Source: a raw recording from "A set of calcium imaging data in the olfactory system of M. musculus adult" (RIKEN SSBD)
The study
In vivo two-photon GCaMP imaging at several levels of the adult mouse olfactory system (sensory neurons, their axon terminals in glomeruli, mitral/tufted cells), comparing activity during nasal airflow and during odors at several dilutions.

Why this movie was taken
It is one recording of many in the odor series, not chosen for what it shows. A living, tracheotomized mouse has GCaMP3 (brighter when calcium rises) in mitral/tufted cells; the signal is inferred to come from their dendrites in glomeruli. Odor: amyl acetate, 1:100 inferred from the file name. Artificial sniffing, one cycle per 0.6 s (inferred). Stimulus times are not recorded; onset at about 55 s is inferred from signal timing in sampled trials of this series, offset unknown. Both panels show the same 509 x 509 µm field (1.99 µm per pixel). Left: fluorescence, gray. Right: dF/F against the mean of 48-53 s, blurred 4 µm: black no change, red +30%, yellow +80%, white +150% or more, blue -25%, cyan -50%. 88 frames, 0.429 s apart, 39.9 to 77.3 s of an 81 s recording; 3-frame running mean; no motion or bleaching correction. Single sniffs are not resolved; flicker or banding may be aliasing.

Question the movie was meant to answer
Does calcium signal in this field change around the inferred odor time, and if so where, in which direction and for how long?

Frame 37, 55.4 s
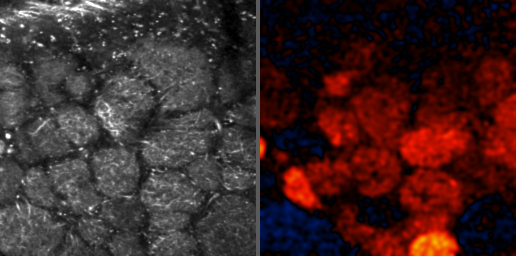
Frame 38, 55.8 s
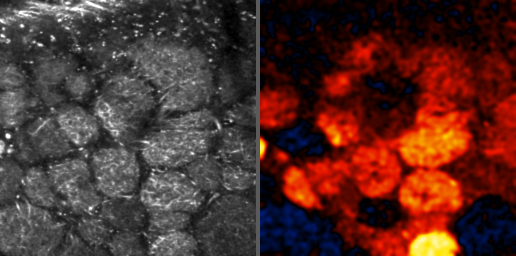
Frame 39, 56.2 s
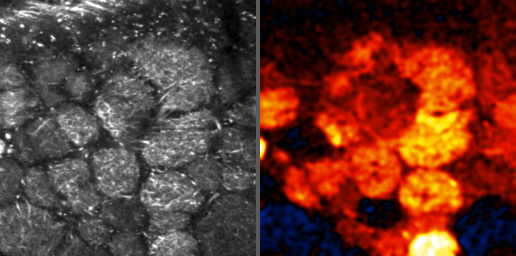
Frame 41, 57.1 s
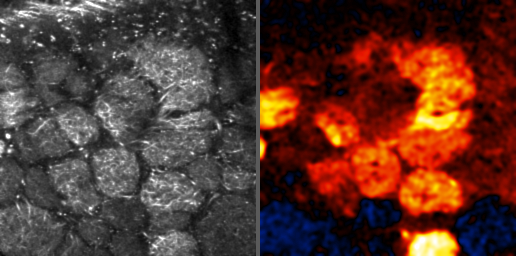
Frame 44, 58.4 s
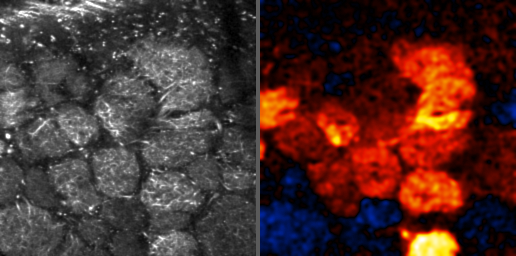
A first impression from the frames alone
One apparent glomerular outline holds two halves with opposite odor schedules. Seen: in the fluorescence panel the two territories form what looks like one oval. From 55.8 s only one half brightens, with an abrupt internal border. It peaks by about 57 s and fades, while the other half grows slowly to about 20% and peaks near 30% at 67.4-67.8 s. Established: tufts within one glomerulus usually share receptor input and are electrically coupled. Inference: these are either two abutting glomeruli without a visible cell-poor or cell-rich seam between them, or one glomerulus with functionally separate compartments. The second would be unusual. The persistent spot in the active half shows further structure below the glomerular scale.

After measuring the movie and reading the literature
Probably two touching glomeruli, not one split
In the mouse smell center, a patch that looks like one oval unit is probably two touching units: in three of three recordings of the same field, one part brightens soon after the odor seems to start, while the other builds slowly and flares about when the odor seems to stop.

What could not be tested comes first. Whether this patch is one glomerulus or two needs labeled axons, nuclei, depth or more odors. None is available, and one seam control went against the two-glomeruli reading.

The functional contrast is seen in 3 of 3 trials of one patch in one animal. In the gray panel the right part reaches half its rise at 55.8 s, peaks at +58% at 57.5 s and collapses near 67-68 s. The left part starts about a second later, climbs to 16-29%, and flares to +43% at 67.4 s as its neighbor falls. 'Opposite' holds only at that late change. Each trial, classified with templates from the other two, assigns 582 of 582 right and 960-961 of 962 left pixels to their own part. Drift is at most 0.15 pixel and saturation negligible. The running mean blurs timing by about 0.4 s and the color scale hid the true peak size, but averaging, excerpting or scaling cannot make adjacent tissue move in opposite directions in three recordings. A single plane could, however, hide a tilted gap or merge two glomeruli into one outline.

The anatomy is mixed. Dark clefts enter the border from both sides (0.34-0.65 of flank brightness), yet about 20 um in the middle has no clear trough. Lines joining the centers have a median trough of 0.82, like glomerular interiors (0.77-1.09) and unlike 7 of 8 other pairs (0.27-0.58). Activity before odor points the other way: the parts correlate at 0.41, 0.25 and 0.08, within the range for different glomeruli, whereas 66 of 66 within-territory values were 0.58-0.97.

Neighboring glomeruli normally receive different receptors and respond differently (established). I therefore put two abutting glomeruli at about 80%, one glomerulus with mixed sensory input at about 15%, and output compartments sharing one input at about 3%. These are inferences. Independent baseline activity cannot separate the first two. The bright spot differs in amplitude, not schedule.

The nearest paper opened, PMC6265328, already shows microdomains within one outline, in about 5% of active glomeruli of normal or heterozygous mice. ON and OFF groups of mitral/tufted glomeruli are also published (PMC13066794). What would be new is only one output-side timing example, if this is a single glomerulus. What causes the slow rise and late flare is untested, and odor end is inferred.

The source paper was not readable. Result: a real, repeatable contrast between two territories, most likely ordinary neighbors.

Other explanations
(1) One glomerulus with mixed sensory input, as microdomains (about 15%). For: 20 um without a seam; known at about 5% of active glomeruli in OMP+/- and OMP+/+ mice (PMC6265328). Against: clefts from both sides. The time courses and baseline correlation do not separate this from two glomeruli.
(2) One glomerulus with one receptor input but separate output compartments (about 3%). For: sister cells can differ in timing (PMC6597857). Against: low shared baseline fluctuation and two solid territories; cell-level differences would be expected to intermingle (inference).
(3) Drift, focus, saturation, blur or color scaling (below 2%). Against: see; opposite changes in adjacent tissue, 3 of 3 trials, gray panel. Axial focus change was not measured directly.
(4) Out-of-focus light adding to Q's slow rise (minor part possible, untested). Q's flare comes as A falls, so it is not bleed-through from A.

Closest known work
Nearest, PMC6265328 (opened): two-photon imaging shows contiguous microdomains with distinct odor responses inside one anatomical outline; 4.8% of active glomeruli in OMP+/- and 4.8% in OMP+/+ GCaMP3 mice, 24.7% in OMP-/-. Same: one outline, sharply separated territories. Differs: sensory axons, many odors, depth series, receptor labels; here inferred output dendrites, one odor, time course. Left as new: at most one more example, seen as a timing difference on the output side, and only if this is one glomerulus, which is unproven.
PMC13066794 (opened): mitral/tufted dendrite imaging with distinct, anticorrelated ON and OFF groups. Differs: mesoscale, 5 s odors, not about shared outlines.
PMC3578271 (opened): responding glomerular regions 87% ON, 11% inhibited, 2% OFF; OFF cells tied to offset by varying duration, isoamyl acetate example.
PMC6597857 (opened): diverse timing among mitral/tufted cells, also sister tufted cells, under artificial inhalation.
PMC11908152 (opened): excited and suppressed mitral/tufted glomeruli in the same fields.
PMC5890244 (abstract only): sister mitral/tufted cells of one identified glomerulus respond with diverse timing.

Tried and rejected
Against my reading: center-to-center lines show little seam (17 of 21 lines at or above 0.75), unlike 7 of 8 other pairs; brightness connects the two parts more than either to other neighbors. Control limits: ROIs are hand-drawn; not all pairs abut; the lines cover only the middle 40 um of the border, so they miss the clefts.
A straight border profile was mixed because the border curves. The first seam window missed the trough and was redone with border and baseline from different trials. Baseline correlations of quarters gave 0.67-0.95 within and -0.13 to 0.41 across, consistent with a check. Right part A is not uniform in amplitude: k-means spreads it over 5 classes, Q over essentially one (922 of 924 pixels). A dip of Q before its rise (-4 to -5%, 3 of 3 trials) is 1-2 SD and begins before odor in trial 4, so suppression is not claimed. Odor end is inferred from a shared fall near 67-68 s (14-20% of bright tissue fell, 7-12% rose). Drift and saturation rejected.

